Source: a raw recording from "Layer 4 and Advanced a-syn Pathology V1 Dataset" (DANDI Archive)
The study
Alpha-synuclein preformed fibrils, which seed Lewy-like aggregates, were injected into mouse primary visual cortex (V1), and neuronal calcium was imaged there in vivo 3-6 months later in Scnn1a-Cre:GCaMP8s mice, and at an advanced stage in Thy1-jRGECO1a mice.

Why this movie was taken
It is one of many runs collected to follow V1 activity after injection. Live mouse 1805 (Scnn1a-Cre:GCaMP8s), 3 months after injection, 300 um deep; the file does not say whether it got fibrils or was a control. The run is labelled DG, read as drifting gratings; stimulus times are not stored. Two-photon imaging of GCaMP8s, targeted mainly to layer 4 excitatory neurons, brighter when they fire; aggregates are not labelled. Left: fluorescence, fixed contrast. Right: dF/F of the same field against each pixel's 30th percentile, 0% (black) to +108% (white); fine speckle is noise, embossed edges are motion. Excerpt of raw frames 397-996 of 1500 (10 Hz), 4 averaged per frame: 150 frames, 0-59.6 s from clip start. Rigidly aligned, smoothed, downsized; brief events are blurred. Scale not recorded; view may be rotated or mirrored.

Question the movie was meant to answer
How does calcium activity of labelled V1 neurons behave over time and across the field during a visual stimulation run?

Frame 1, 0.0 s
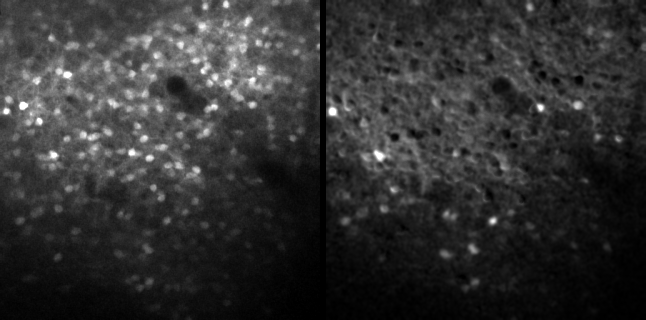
The labelled cells are mostly layer 4 excitatory neurons of V1, the main cortical recipients of visual input from the thalamus, which they pass on largely to layer 2/3. When one fires, calcium enters through voltage-gated channels, GCaMP8s binds it and brightens, then dims as pumps clear the ion. In mouse V1, drifting gratings usually drive orientation-tuned subsets of cells, intermixed rather than grouped in columns. The run tests whether this population responds selectively and in time three months after injection, when seeded alpha-synuclein might have altered excitability or synapses; this animal's treatment is unknown.

At this moment the network is moderately active, with sparse somatic firing. Hundreds of somata crowd one half of the field and thin out toward the other, through uneven expression, a tilted plane or poorer optics. Only a scattered handful stand far above their own baselines, and several cells that are bright in raw fluorescence are not among them, so resting brightness partly reports indicator level. Between somata, the neuropil is diffusely raised, probably from calcium in many dendrites and axons, though out-of-focus light or slow drift could add to it. The small dark holes are probably quiet somata within it; the large dark gap is probably a blood vessel, which lacks indicator.

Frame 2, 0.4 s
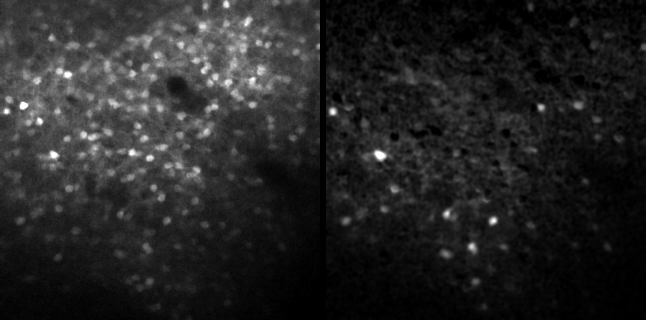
The shared activity in the neuropil falls steeply but does not vanish, while a few neurons keep firing or fire harder. Within 0.4 s the diffuse dendritic and axonal signal across the densely labelled half drops from about 25% to 10% above baseline. The strongest soma stays at the top of the range, and in the sparse half one cell brightens clearly and two or three others slightly. Others, including the pair beyond the vessel, dim.

A fall this fast argues against slow drift as the main cause of the earlier haze. It fits the end of a brief, synchronous volley, with calcium cleared quickly from thin processes that have a high surface-to-volume ratio, while somata that are still spiking, or clearing calcium more slowly, stay bright. The volley could have been visual or linked to arousal or running; without stimulus times this cannot be settled. The crescent-edged cells of the previous frame also fade, so tissue movement probably contributed to how single cells changed.

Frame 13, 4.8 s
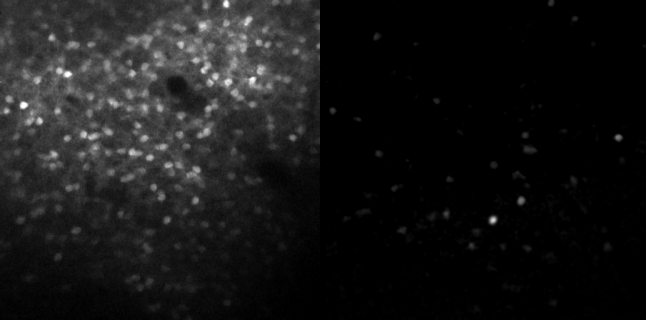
The active set of neurons is turning over, with different cells taking their turn within a few seconds. The soma that dominated at 0.4 s dims from 1.6 s and is faint now, as expected when firing stops or slows and calcium is pumped out. Around 3.2 to 3.6 s other cells peak, including an isolated one at the far edge of the field and one in the sparse half. That cell's close neighbour had dimmed by then, but brightens again to the ceiling at 4.0 s, so it probably fired a second burst.

Neuropil signal decays to about 2 s, returns at 3.2 to 4.0 s together with these new transients, which suggests a second shared volley, then is gone by 4.4 s.

The drop continues to 4.8 s, when fluorescence in the dense half stands about 14% below its median for the minute. The somata stay sharply defined through it, so a real fall in diffuse signal explains it better than a focus shift. The turnover could reflect changing gratings or spontaneous activity.

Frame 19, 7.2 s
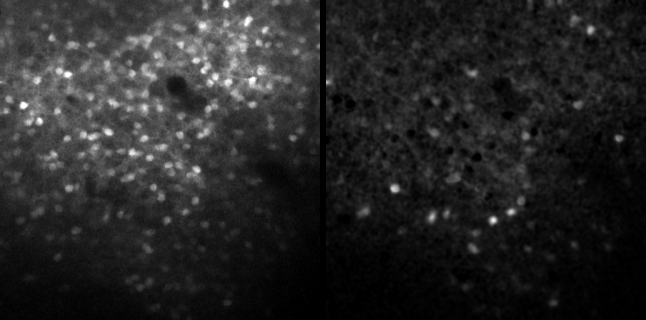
The network swings from near silence into a third shared rise, which builds rather than bursts. After quiet through 5.2 s and a faint flicker at 5.6 s, neuropil signal climbs steadily from 6.0 to 7.2 s. It looks strongest in the densely labelled half, but fluorescence in the dim half rises by a similar fraction, so the shared signal spans the field. GCaMP8s responds much faster than this, so the ramp probably reflects input recruiting more dendrites and axons.

Somata join selectively. One cell at the edge of the dense region appears by 6.0 s and brightens through 7.2 s, and a pair in the sparse half follows. Two neighbours in the dense half peak at about 6.4 s and fade while the neuropil still rises. The dominant sparse-half soma stays bright throughout, suggesting sustained firing, while its partner dims and a cell between them takes over.

Sharp dark holes show somata that do not share the rise, which argues against uniform drift, although a focus change could deepen them. Rises about 3–4 s apart could follow the gratings, but three are too few to tell.

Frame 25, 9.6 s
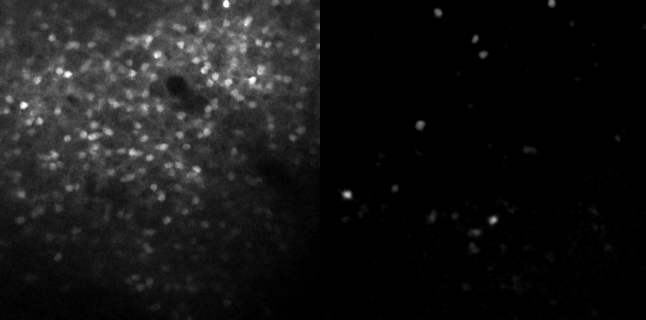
The third shared rise ends while a new set of neurons takes over, so somatic firing outlasts the population signal. Neuropil calcium stays high to 8.0 s, about 2 s after the ramp began, falls sharply by 8.4 s, lingers as faint patches through 9.2 s and is gone by 9.6 s. Such a fall suggests that shared input stopped and thin processes cleared calcium, though a small focus shift could add to the field-wide drop.

New cells switch on late. A close pair in the dense half and a lone soma below them appear at 8.0 s, just before the collapse; the lone soma peaks around 8.4–8.8 s, then fades. Another cell joins by 8.8 s, and one at the edge of the field brightens from 9.2 to 9.6 s. Their staggered onsets argue against one common burst.

The dominant sparse-half soma remains active, while its companions from the ramp fade. Its persistence across these handovers suggests prolonged or repeated firing, perhaps less tied to whatever drives the volleys.

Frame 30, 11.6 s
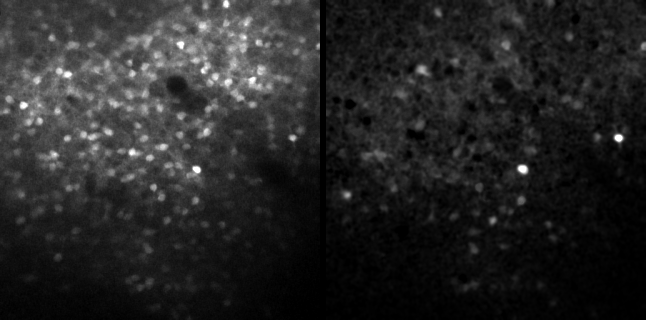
The network enters a fourth shared rise, which again builds gradually and now recruits two neurons very strongly. Faint neuropil signal returns at 10.0 s, is clearest in the middle of the dense half at 10.4 s, and covers most of that half by 11.6 s. This fits accumulating input to many dendrites and axons, although its shifting patchiness could include a focus change.

A soma at the border of the dense region and the isolated one beyond the vessel brighten stepwise from 10.0 s and reach the display ceiling by 11.2 s, suggesting sustained or repeated spiking rather than one brief burst. The isolated cell also peaked at 3.2 to 3.6 s, about 8 s earlier. Other dense-half somata join only weakly or later, while neighbours remain as dark holes at or below baseline, so recruitment is selective.

The previous active set fades, including the field-edge cell and the late pair. The dominant sparse-half soma also weakens until 11.2 s, so its firing is less continuous than I suggested. Although the rises begin at loose intervals, they crest at 3.6, 7.2 and 11.6 s, close to 4 s apart, which makes a repeating stimulus a real possibility.

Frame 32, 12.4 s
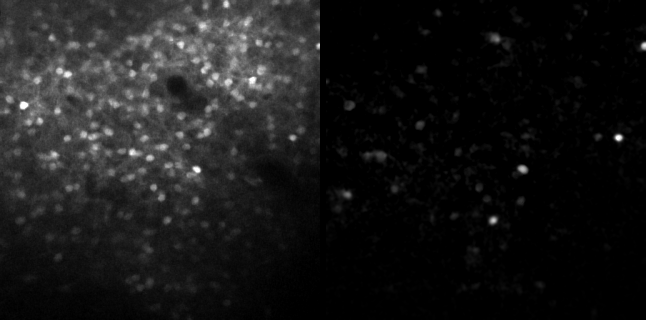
The fourth shared rise shuts off while selected neurons keep firing or start anew. Neuropil calcium weakens by 12.0 s and is almost gone at 12.4 s, repeating the gradual build-up and fast collapse of the third rise. Loss of shared input followed by rapid clearance from thin processes would explain this, although a small focus shift could exaggerate so broad a drop.

Several somata change in the opposite direction, which dimming of the whole field cannot explain. A densely labelled neuron that was a dark hole at 11.6 s now stands above its baseline, so quiet cells are not permanently silent. A different field-edge cell, on the far side of the vessel, climbs strongly from 11.6 s, while the edge cell of the previous set keeps fading. The sparse-half soma that probably dominated earlier recovers from 12.0 s, suggesting another burst. Of the two strongest cells, the border neuron begins to dim while the other stays near the ceiling, so their firing is not locked together.

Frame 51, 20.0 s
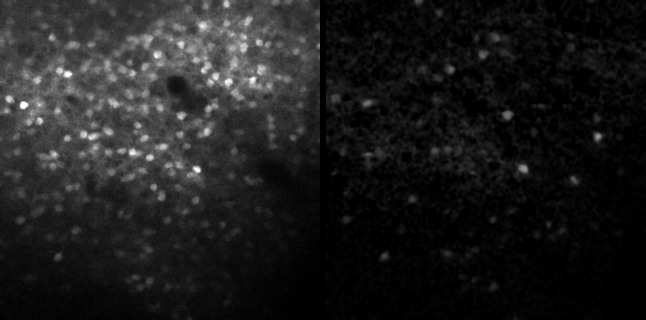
The V1 network falls to its deepest lull so far, then passes through a fifth and a sixth shared rise, making the timing look regular. At 13.2 s fluorescence across the field is about 20% below its usual level and only three somata stand out. Neuropil calcium returns within 0.4 s, spreads broadly around somata that stay as dark holes, crests at 15.6 s and is gone by 16.4 s. After flickers at 17.2 and 18.0 s it rises again, crests at 19.6 s and is already fading at 20.0 s. Five rises have now crested 3.6 to 4.4 s apart, which strengthens the case for a repeating input, probably the grating cycle.

Recruitment is staggered even between neighbours: one dense-half neuron is active at 14.8 s and the cell beside it joins at 15.6 s. Both fade over several seconds with renewed peaks, so spiking probably continued. The dominant sparse-half soma finally falls nearly silent by 18.8 s. Between the rises a cell beside the vessel brightens and the border neuron recovers, so somatic firing does not require a shared rise.

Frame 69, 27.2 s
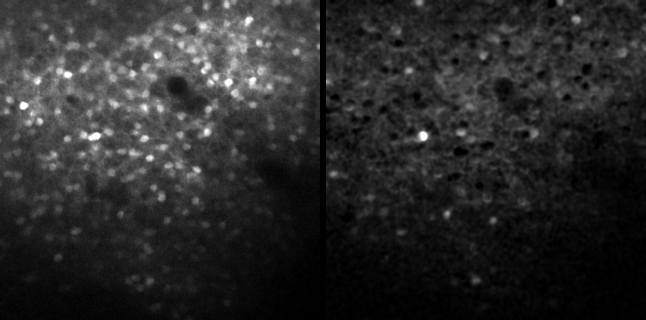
The sixth shared rise dies away, a weak seventh comes and goes, and the V1 network then climbs into a broader, longer one. Neuropil signal is gone by 20.4 s and almost no soma is strongly active from 21.2 to 22.4 s. A weak rise at 22.4 to 23.6 s crests near 23.2 s, about 4 s after the last crest, and vanishes by 24.4 s. Signal returns abruptly at 25.6 to 26.0 s, dips, and strengthens through 27.2 s, which fits common input, probably visual or arousal-related, reaching many dendrites and axons.

Firing again passes between cells. The border and vessel-side neurons fade by 23.6 s. The field-edge cell beyond the vessel, which had fired at 12.4 s, reaches the ceiling at 24.4 s while the neuropil is empty. The formerly dominant sparse-half soma persists weakly through the lull and peaks at 25.6 s. As it dims, a dense-half neuron climbs from near baseline to the ceiling within 1.2 s, suggesting a strong spike burst.

Many neighbours become dark holes with embossed edges, yet the tissue shifts by only a small fraction of a soma, so movement distorts single cells more than the broad signal.

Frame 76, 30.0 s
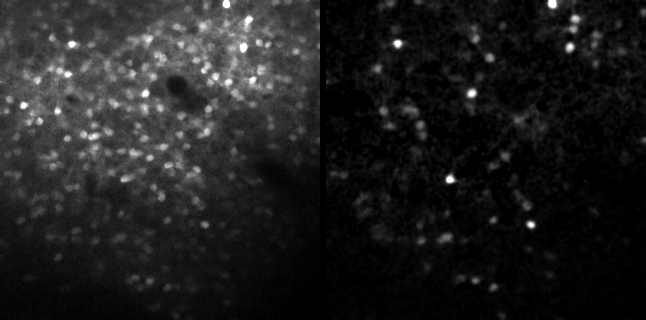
The shared rise holds, surges to the strongest level so far and then collapses, handing activity to the largest set of firing neurons yet. Neuropil calcium stays near 20% above baseline at 27.6 to 28.0 s, dips, then jumps to almost 30% at 28.8 s and is nearly gone by 30.0 s. The vessel lumen brightens by the same fraction as its surroundings, so much of the haze is probably out-of-focus or scattered light from active tissue at other depths, added to local processes. Dark holes with embossed edges at 28.0 s show tissue movement, but the surge comes as they become fewer.

The dense-half neuron that peaked at 27.2 s gains an adjacent active partner, and both fade after 28.4 s. At 28.8 to 29.2 s several cells leap from baseline to the ceiling together, including one beside the vessel, one at the dense region's border and one in the sparse half; another dense-half cell peaks at 29.6 s. About 12 to 15 of some 200 somata are then strongly active, against a usual handful, and several stay bright as the neuropil empties. A grating change could recruit such a set, but so could arousal.

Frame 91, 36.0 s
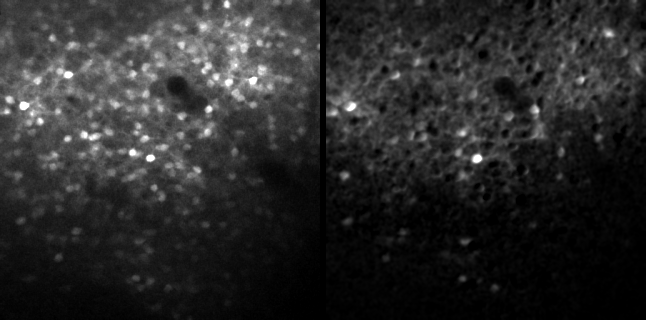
The V1 network falls quiet, shows a short shared rise, goes quiet again, then enters another broad rise. Most of the strong set from 30.0 s has faded by 31.2 s. Neuropil calcium returns abruptly at 31.6 s, soon strongest in the lower dense half, and is gone by 32.4 s, about 4 s after the crest near 28 s. After a deep lull at 33.2 s it creeps back from 34.0 s and strengthens sharply at 35.6 to 36.0 s, again about 4 s later, suggesting common input to dendrites and axons.

Two neighbouring dense-half neurons overlap but peak at different times. One jumps to the ceiling at 32.0 s as the other rises weakly; the second then falls to baseline while the first stays above half its peak. Both climb into 35.6 s, after which the first declines and the second reaches the ceiling at 36.0 s. Such cells probably share some input but differ in tuning or gain. A field-edge soma also brightens strongly at 36.0 s.

Many somata are now dark holes with embossed edges, so tissue movement probably exaggerates their silence. The tissue shifts by only a small fraction of a soma, too little to create the broad rise.

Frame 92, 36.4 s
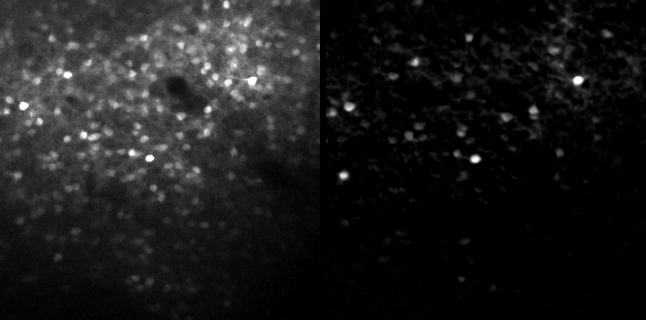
The shared rise collapses within 0.4 s, while selected V1 neurons stay active or fire more strongly. Neuropil calcium drops almost to baseline, leaving faint patches mainly beyond the vessel. Fluorescence across the field falls by nearly a fifth of its usual level, the largest single step so far, in the dense half, the sparse half and the vessel lumen alike. Loss of shared input, with rapid clearance from thin processes here and at other depths, would explain it. The tissue is still displaced about as much as at 36.0 s and somata keep embossed edges, so resettling in the plane cannot account for the drop; a change in depth could still add to it.

Somatic changes in the opposite direction are the clearest sign of firing. A neuron beyond the vessel climbs from a moderate signal to the display ceiling, and another near the field edge, below the soma noted earlier, nearly doubles; both probably fired new spikes. The dense-half neuron already at the ceiling stays there, so its activity does not depend on the haze, while its close neighbour falls to a low level and the sparse-half cells fade. This again suggests selective firing, though its trigger, visual or internal, remains unknown.

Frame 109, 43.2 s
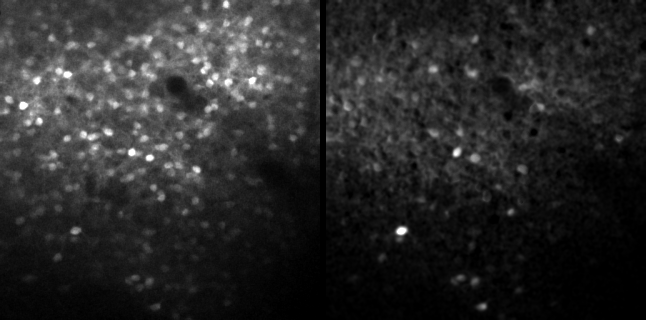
The V1 network goes quiet, passes through a complete shared rise, and then enters another. Most neurons that were strong at 36.4 s have dimmed by 37.6 s, and other dense-half somata are moderately active by 38.8 s. Neuropil calcium rises at 39.2 s, crests at 39.6 s at about 15% above baseline and is gone by 40.4 s. After a brief return at 41.2 s it builds from 42.0 s and becomes strong at 43.2 s. Crests thus still fall about 4 s apart, fitting a repeating common input. The vessel gap looks dark, but its lumen brightens by the same fraction as the tissue around it, so out-of-focus or scattered light contributes to the haze.

A dense-half neuron reaches the ceiling with the crest at 39.2 to 39.6 s. Another near the dense region's border peaks at 40.0 s and fades over the next few seconds. Its signal forms a ring, as expected when the indicator is largely excluded from the nucleus. A sparse-half neuron is active at 42.0 s and near the ceiling by 42.4 s, before the broad rise, brightening in raw fluorescence too. In the dense half, the soma beside the one at the ceiling at 36.4 s is now the stronger of the two, although both are active.

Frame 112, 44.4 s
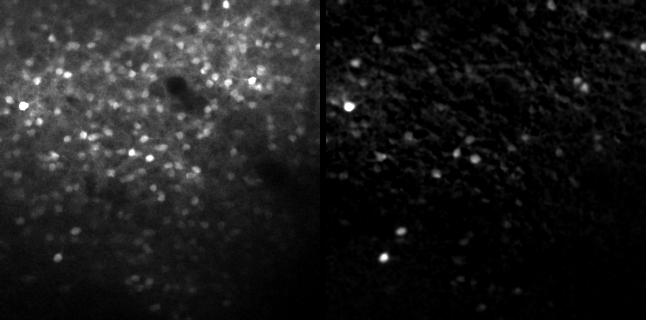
The shared rise crests and collapses as firing passes to new neurons that switched on before it ended. In the sparse half, the neuron at the ceiling at 43.2 s begins to dim from 44.0 s, while its close neighbour appears at 43.6 s and holds the ceiling from 44.0 s. Raw fluorescence shows the same exchange, so these two probably receive different input or respond to it at different times.

A dense-half neuron near the field edge also climbs from weak signal to the ceiling within 0.8 s, amid a local glow. It stays there once the neuropil empties, suggesting a strong spike burst with continued firing. The dense-half neighbours change rank as the stronger one fades, and several sparse-half cells go quiet.

Neuropil calcium crests at 43.6 s, 4 s after the previous crest, weakens slightly by 44.0 s and is mostly gone at 44.4 s. Embossed edges persist through 44.4 s, so the tissue has not simply resettled, and real loss of shared signal probably explains most of the drop. The opposite somatic changes are more securely neural.

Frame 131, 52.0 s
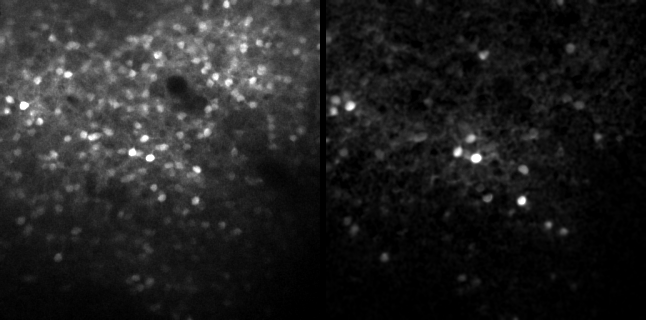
The V1 network falls almost silent, then passes through two further shared rises. At 45.6 s the field-edge neuron is the only strongly active cell. Neuropil calcium rises faintly at 46.0 to 46.4 s together with several dense-half somata, which stay active when it dips at 46.8 s. It crests at 47.6 s, is gone by 48.4 s, and builds again from 50.4 s to a crest at 51.6 s. The crests keep the roughly 4 s spacing, as expected if one repeating stimulus drives the shared signal.

The field-edge neuron stays bright throughout, far longer than one GCaMP8s transient should last, suggesting sustained or repeated spiking. Several close neighbours join it at 48.0 s, beside a dark hole, then follow different courses, which suggests partly shared input.

With the later rise, two dense-half neighbours, probably the pair followed earlier, brighten strongly together, reaching or nearing the ceiling by 52.0 s, so they share at least some drive. A neuron near the border of the dense region also climbs to the ceiling, perhaps driven by a new grating or an internal change.

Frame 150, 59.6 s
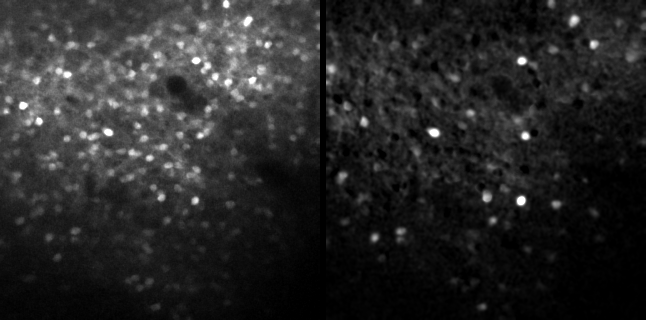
The V1 network goes quiet, then hands activity to a different set of neurons across a further series of shared rises. Neuropil calcium is gone at 52.8 s, returns modestly at 53.6 to 54.0 s, rises to 56.4 s, ebbs, and rises again at 58.8 to 59.2 s. The dense-half neighbours from 52.0 s, with a third cell beside them, decline unevenly and brighten again at about 56 s before fading, suggesting renewed spiking under partly shared input.

A neuron beyond the vessel jumps from near baseline to the ceiling at 56.4 s and a dense-half neuron at 56.8 s. Both stay there through 59.6 s and raw fluorescence confirms both, so strong, sustained firing is likely. Another dense-half cell and the border neuron, which had faded to about a quarter of its peak, reach the ceiling by 58.8 s, while a sparse-half cell weakens as its neighbour brightens.

Embossed holes at 58.4 to 59.6 s mean tissue movement distorts individual cells. Across the minute, the shared crests recur about every 4 s while the firing cells change, so a repeating grating probably drives the shared signal. Without stimulus times or treatment, neither tuning nor a synuclein effect can be inferred.

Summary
Layer 4 excitatory neurons of V1 receive thalamic visual input and pass it on; calcium entering as they spike brightens GCaMP8s. Over the minute, two kinds of activity overlapped. First, a diffuse signal, probably from many dendrites and axons in and out of focus, rose and fell across the whole field about every 4 s. It crested near 3.6, 7.2, 11.6, 15.6, 19.6, 23.2, 27.6–28.8, 31.6, 36.0, 39.6, 43.6, 47.6, 51.6, 56.4 and 59.2 s, usually 10–20% above baseline and almost 30% at 28.8 s. Most rises built over 1–3 s and collapsed within about 0.4–0.8 s.

Second, a small, changing set of somata fired strongly: usually no more than nine of about 200, but 12–15 at 28.8–29.2 s. The strongest cells at 0, 9.6, 27.2, 36.4 and 59.6 s were largely different, though some returned. Somatic activity often outlasted the shared signal (9.6, 30.0, 44.4 s), and some cells stayed bright for seconds, suggesting sustained or repeated spiking.

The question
The movie answers this partly. It shows sparse, selective firing that turns over within seconds: compare the active somata at 9.6, 27.2, 36.4 and 59.6 s. Active cells are scattered among quiet neighbours, with no consistent travelling wave. Beneath this turnover the shared signal keeps a roughly 4 s rhythm, with the same timing in both halves of the minute. A repeating grating is the most likely driver, but stimulus times are missing, so visual drive cannot be proven or tuning measured. In-plane movement of a small fraction of a soma distorts single cells but cannot produce the broad rises. The vessel lumen brightens by about the same fraction as the tissue, so out-of-focus light is a large part of the haze. Without known treatment, nothing here bears on alpha-synuclein.

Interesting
First, the 4 s rhythm. That cycle carries about 42% of the faster variation in the shared signal here and 11–29% in four other grating runs, but 5% in one spontaneous run of the same mouse. Elsewhere, V1 neuropil follows gratings more reliably than single cells and is coherent over at least 200 µm (PMC5519560). A fluctuation in laser power or detector gain would scale soma contrast equally, yet the contrast of steady somata grew only about a fifth to a third as much. Confidence in the rhythm is high, in a visual cause moderate; aligning to logged grating onsets and a grey-screen run would test it.

Second, some cells stayed bright far longer than one GCaMP8s transient should last: the field-edge cell from 44.4 to 52.0 s, and two cells from 56.8 to 59.6 s. This could be a sustained sensory response, state-dependent firing or raised excitability. I am fairly confident of the prolonged signal, not its cause; targeted electrophysiology and comparison of fibril-injected with control mice would help.

Third, cells share input only in part. Two dense-half neighbours peaked at different moments at 32–36 s and 42–44 s yet fired together at 52 s, and over the minute their signals rose together (correlation about 0.6). One neuron at the field edge beyond the vessel fired at 12.4, 24.4, 44.8 and 56.4 s, gaps close to whole multiples of 4 s, which could be a preferred grating returning. Confidence is low with so few repeats; neuropil-corrected traces with logged orientations would settle it.

